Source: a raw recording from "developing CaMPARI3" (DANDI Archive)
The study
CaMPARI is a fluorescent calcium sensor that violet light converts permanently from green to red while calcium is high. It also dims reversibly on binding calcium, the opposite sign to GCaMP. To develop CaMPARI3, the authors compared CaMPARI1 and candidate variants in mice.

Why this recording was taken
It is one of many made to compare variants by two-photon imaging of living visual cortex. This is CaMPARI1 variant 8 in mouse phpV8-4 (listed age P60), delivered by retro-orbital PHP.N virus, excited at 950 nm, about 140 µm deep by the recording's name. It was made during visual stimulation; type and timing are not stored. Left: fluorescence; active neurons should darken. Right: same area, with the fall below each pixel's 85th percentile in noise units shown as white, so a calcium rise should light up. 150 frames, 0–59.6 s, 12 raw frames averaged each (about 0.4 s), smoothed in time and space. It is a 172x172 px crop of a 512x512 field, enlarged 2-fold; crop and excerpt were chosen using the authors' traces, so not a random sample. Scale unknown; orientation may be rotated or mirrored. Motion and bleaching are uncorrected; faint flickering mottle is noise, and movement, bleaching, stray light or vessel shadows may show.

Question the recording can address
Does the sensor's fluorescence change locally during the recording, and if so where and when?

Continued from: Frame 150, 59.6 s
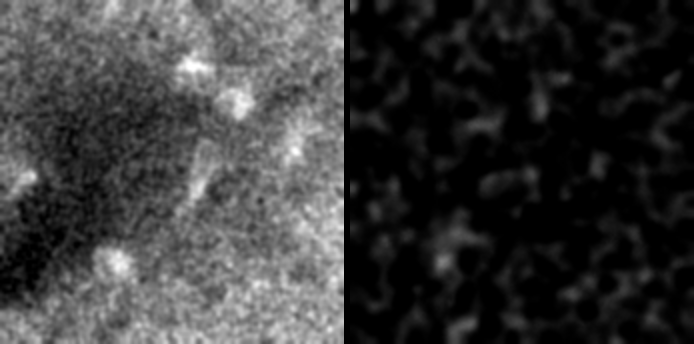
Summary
Layer 2/3 neurons (layer inferred from depth) express a CaMPARI1 variant that dims when calcium entering during spiking binds its calmodulin, and brightens again as pumps and buffers clear calcium. About half a dozen somata stay mostly bright above labelled neuropil, so most of their sensor is probably calcium-free, though sparse spikes could be missed.

Until 24.4 s there are only weak candidates, in the adjacent pair near 4.4 s and in one soma at 12.8–14.0 s. From 24.8 s the lower neuron of the pair dims, filling its soma by 26.0 s with a loss of 7–8%, against about 2% in neuropil. It recovers by 28.8 s, probably a brief calcium rise. Its partner and the two somata bordering the vessel shadow dip by 5–6% near 26 s; the rounded one stays dim to about 28 s.

Later candidates are weaker: the partner with the rounded soma at 36.0–37.2 s, the rounded soma at 43.2–45.6 s, and the lower neuron again at 56.8–59.2 s. Brightness recovers repeatedly, near-maximally at 32.4 and 48 s, so cumulative bleaching is small. The tissue holds its position and cell outlines do not change beyond noise.

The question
The movie answers this partly. The sensor's fluorescence does change locally, once convincingly: in the lower paired soma from about 24.8 to 28.8 s. Frames from 24.8 to 26.0 s show the fall in fluorescence, and those from 26.4 to 28.8 s the slower recovery. Dimming that fills one soma, goes deeper and lasts longer than in its neighbours, and reverses in place favours calcium over bleaching, sideways movement or general light loss. A shared dip overlaps the episode, so its size and decay are uncertain, and a slight depth shift may contribute to that shared part. The other events remain ambiguous. Without stimulus times or repeats, visual drive cannot be established.

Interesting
1. Neighbouring somata differ in degree near 26 s: the partner dips less and recovers sooner. They may receive different inputs or have different preferences, as is common in mouse visual cortex, or the partner may express less responsive sensor. Confidence is low from one event. Repeated oriented stimuli, plus targeted recording of both cells, would test this.

2. Weak tissue-wide dimming recurs, notably near 13, 26, 36, 45 and 57 s, with lulls near 20, 32 and 48 s, and it includes the vessel shadow. Blood-volume changes are a strong suspect: in mouse visual cortex, drifting gratings lower the apparent brightness even of calcium-insensitive GFP (PMC12119086), which a dimming sensor could mistake for activity. Neuropil calcium is the alternative. The pattern is clear; its cause is not. A calcium-insensitive second fluorophore, a vessel dye and running or pupil records would separate these.

3. Both paired somata and the two bordering the shadow tend to dip more than the neuropil, often together, while the soma farther across the neuropil does not. This could be loosely shared spiking, or a small depth shift or vessel effect common to those cells. Confidence is low. A calcium-insensitive marker in the same cells, with fast z-stacks, would test it.

